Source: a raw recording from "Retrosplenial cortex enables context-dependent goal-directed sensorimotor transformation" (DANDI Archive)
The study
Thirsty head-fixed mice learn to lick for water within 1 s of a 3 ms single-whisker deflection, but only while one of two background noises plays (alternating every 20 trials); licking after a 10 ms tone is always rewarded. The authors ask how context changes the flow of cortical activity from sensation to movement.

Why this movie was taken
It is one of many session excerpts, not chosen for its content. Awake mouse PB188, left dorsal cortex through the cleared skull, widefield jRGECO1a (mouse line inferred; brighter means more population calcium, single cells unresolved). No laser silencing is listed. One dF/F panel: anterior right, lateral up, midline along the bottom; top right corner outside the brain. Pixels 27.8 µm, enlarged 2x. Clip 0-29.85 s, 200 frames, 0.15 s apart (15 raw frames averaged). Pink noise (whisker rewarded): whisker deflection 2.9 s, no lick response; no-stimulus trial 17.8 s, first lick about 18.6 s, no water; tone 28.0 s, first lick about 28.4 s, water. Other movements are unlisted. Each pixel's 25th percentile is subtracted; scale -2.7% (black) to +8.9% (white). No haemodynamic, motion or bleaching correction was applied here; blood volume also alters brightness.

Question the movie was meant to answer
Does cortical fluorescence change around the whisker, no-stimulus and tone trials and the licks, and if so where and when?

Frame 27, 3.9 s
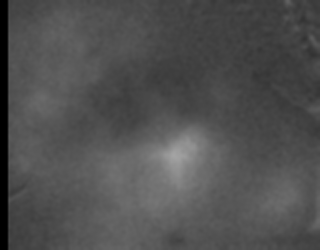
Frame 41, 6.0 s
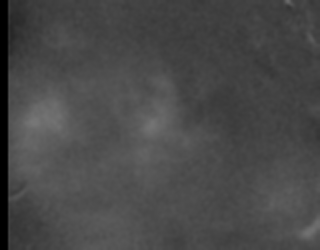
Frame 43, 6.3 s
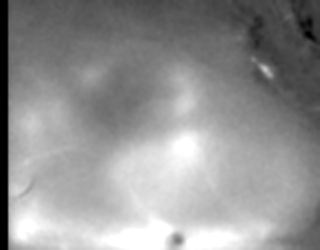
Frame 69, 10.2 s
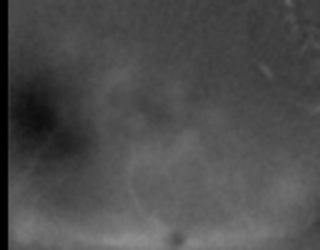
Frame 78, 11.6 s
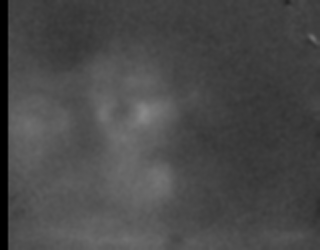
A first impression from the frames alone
The central-medial population appears to be two sites, with the later peak usually at the posteromedial one. The notes treat this population as one focus that outlasts each bout and often peaks twice. In the frames its peak moves. At 6.3 s the brightest spot is compact and anterolateral; by 6.8 s the peak lies posteromedially. At 18.8 s the focus is elongated and reaches the anterolateral site, and at 19.4 s the remnant is posteromedial. The 15.3, 22.1 and 22.2 s remnants are also posteromedial, while the isolated 3.9 s flare sits at the anterolateral site. Forelimb sensory cortex is known to lie anterolateral to hindlimb cortex, so a forelimb-then-hindlimb or trunk order, such as a repeated postural adjustment or push, would explain the double peaks better than one population reactivating. The body-part identity is inference.

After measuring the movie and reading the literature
Two neighbouring cortical spots, loosely ordered within bouts
What looked like one bright patch in the mouse's sensorimotor cortex is probably two partly independent spots about a millimetre apart, likely front-limb and hind-limb areas; in this half-minute the rear spot carried more of the activity late in six of seven bouts, but other recordings gave no consistent order of peaks.

The decisive tests, limb maps, body video and full-rate blood-corrected data, were not available, and the peak order failed to repeat in other movies. What remains is spatial, plus a tendency within one clip.

During bouts of brightening, a patch midway along this mouse's hemisphere stands out. Its peak occupies two positions about 40 displayed pixels apart: 34 of 66 frames at the posteromedial end, 27 at the anterolateral end, 5 between. Posteromedial dominance is firm (over 3 SD in 16 of 64 active frames). Anterolateral dominance is not: no frame passes 3 SD and 3 pass 1%, although display saturation caps the anterolateral site at 6.3 s. Both-way dominance at 3 SD occurs in three of four other calcium movies. Against two sources, one spatial component explains 79% of the patch and factorisation did not split it. I put two populations at 85%.

Timing is a tendency. Both sites start within one or two 0.15 s frames. The posteromedial centre of mass is later in 6 of 7 bouts under all six measurement choices; its peak is later in 5 or 6 of 7. The tone-and-water bout reverses. In the other four movies its peak is later in 6 of 17 bouts, equal in 5 and earlier in 6; the centre of mass is later in 13 of 17, or 10 of 17 without surround subtraction. Slow decay at the posteromedial site explains part of the lag; at three of six late peaks the excess over that model passes 3 SD.

Could processing have made it? Averaging 15 raw frames hides fine onset order and can merge events. The 25th-percentile subtraction is constant in time, so it can offset amplitudes but not create a lag. Clipping affects 6.3-6.45 s, not the later examples. Landmark motion is too small. The 30 s excerpt may simply contain a run of similar bouts. Uncorrected blood volume could distort small lags; the tdTomato control stays within 0.3% of its surround but is one other mouse without licks.

Seen: two positions and late posteromedial weighting in 6 of 7 bouts. Inferred: limb identity, from agreement with published forelimb and hindlimb coordinates, taking a midline dot as bregma. Untested: that movement, posture or pushing caused the order.

The source-paper passages searched do not describe this. The nearest paper opened, PMC7332290, ties hindlimb cortex to body movement during licking, and PMC7026117 separates spontaneous limb motifs. The finding is a plausible instance of known somatotopy, useful as a warning against treating the patch as one population.

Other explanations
1. One population with a drifting peak or wave: 10%. For: ridge at 18.75 and 21.9 s; first spatial component holds 79% of patch variance (second 9%); AL and PM level correlation 0.77. Against: 5 of 66 peaks intermediate; both-way dominance in 3 other movies.
2. Same drive, slower decay at PM, as main cause of the late bias: 25%. For: shared onset; a slow-decay model (tau 0.25 s) improves the fit from R2 0.60 to 0.71. Against: it leaves residuals above 3 quiet SD at 3 of 6 late PM peaks (1.8, 2.9, 2.2% at 6.9, 15.0, 25.95 s); the other 3 (11.25, 19.2, 22.05 s frames tested near or at peak: 0.4, 1.5, 0.7%) do not pass 3 SD, so decay could explain those.
3. Blood volume or motion: 5%. Against: small landmark motion; tdTomato at most 0.30% over surround against about 3-9% in calcium movies. Limits: one other mouse, no listed licks, regions not re-registered; its only high-contrast peaks (9 frames) lie at the region's edge. A haemodynamic effect on small lags is not excluded.
4. PM is trunk or limb motor cortex rather than hindlimb sensory: 25%, overlapping with the best explanation.
5. Order varies with each act and 6 of 7 is a local habit or chance: 60% as the account of order; untested.

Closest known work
Nearest: PMC7332290 (opened, passages): head-fixed GCaMP widefield in a lick task; hindlimb cortex signal tracks hindlimb movement, and licking bouts come with large body movements. Same: limb cortex active with movement in a licking task. Differs: no forelimb-hindlimb order within bouts in the passages read. Left as new: only the partial independence and late posteromedial weighting in 6 of 7 bouts of one clip.
PMC10097678 (opened, passages): forelimb S1 mapped by widefield calcium during passive paw displacement, with forelimb and hindlimb S1 coordinates. Same: positions. Differs: no spontaneous bouts.
PMC7026117 (opened, passages): voltage-dye imaging separates spontaneous forelimb, hindlimb and whisker motifs under light anaesthesia and quiet wakefulness. Same: limb areas activate as distinct motifs. Differs: not movement bouts, no order.
PMC10731520, PMC11136495, PMC10986998 (not opened; openings only): widefield or mesoscale imaging with behaviour; order not mentioned.

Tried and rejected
A check rescaled data twice and is ignored; companion a check returned no peaks and is void; both redone in a check. NMF and SVD do not split the patch cleanly: one component covers most of it. Seed correlation maps are centred on their seeds by construction and not used. Cross-correlation is broad, 0.63 at lag 0 and 0.60 at one frame, so no fine lag is claimed. A check crashed; rerun in a check. Disc positions for PB178 and PB185 were set by eye. In rec_16214103, 24 of 83 peaks fall beyond AL, so two sites do not describe the whole region there. Earlier wording that each site dominates in this clip, and that the layout appears in 4 of 4 movies, is narrowed.

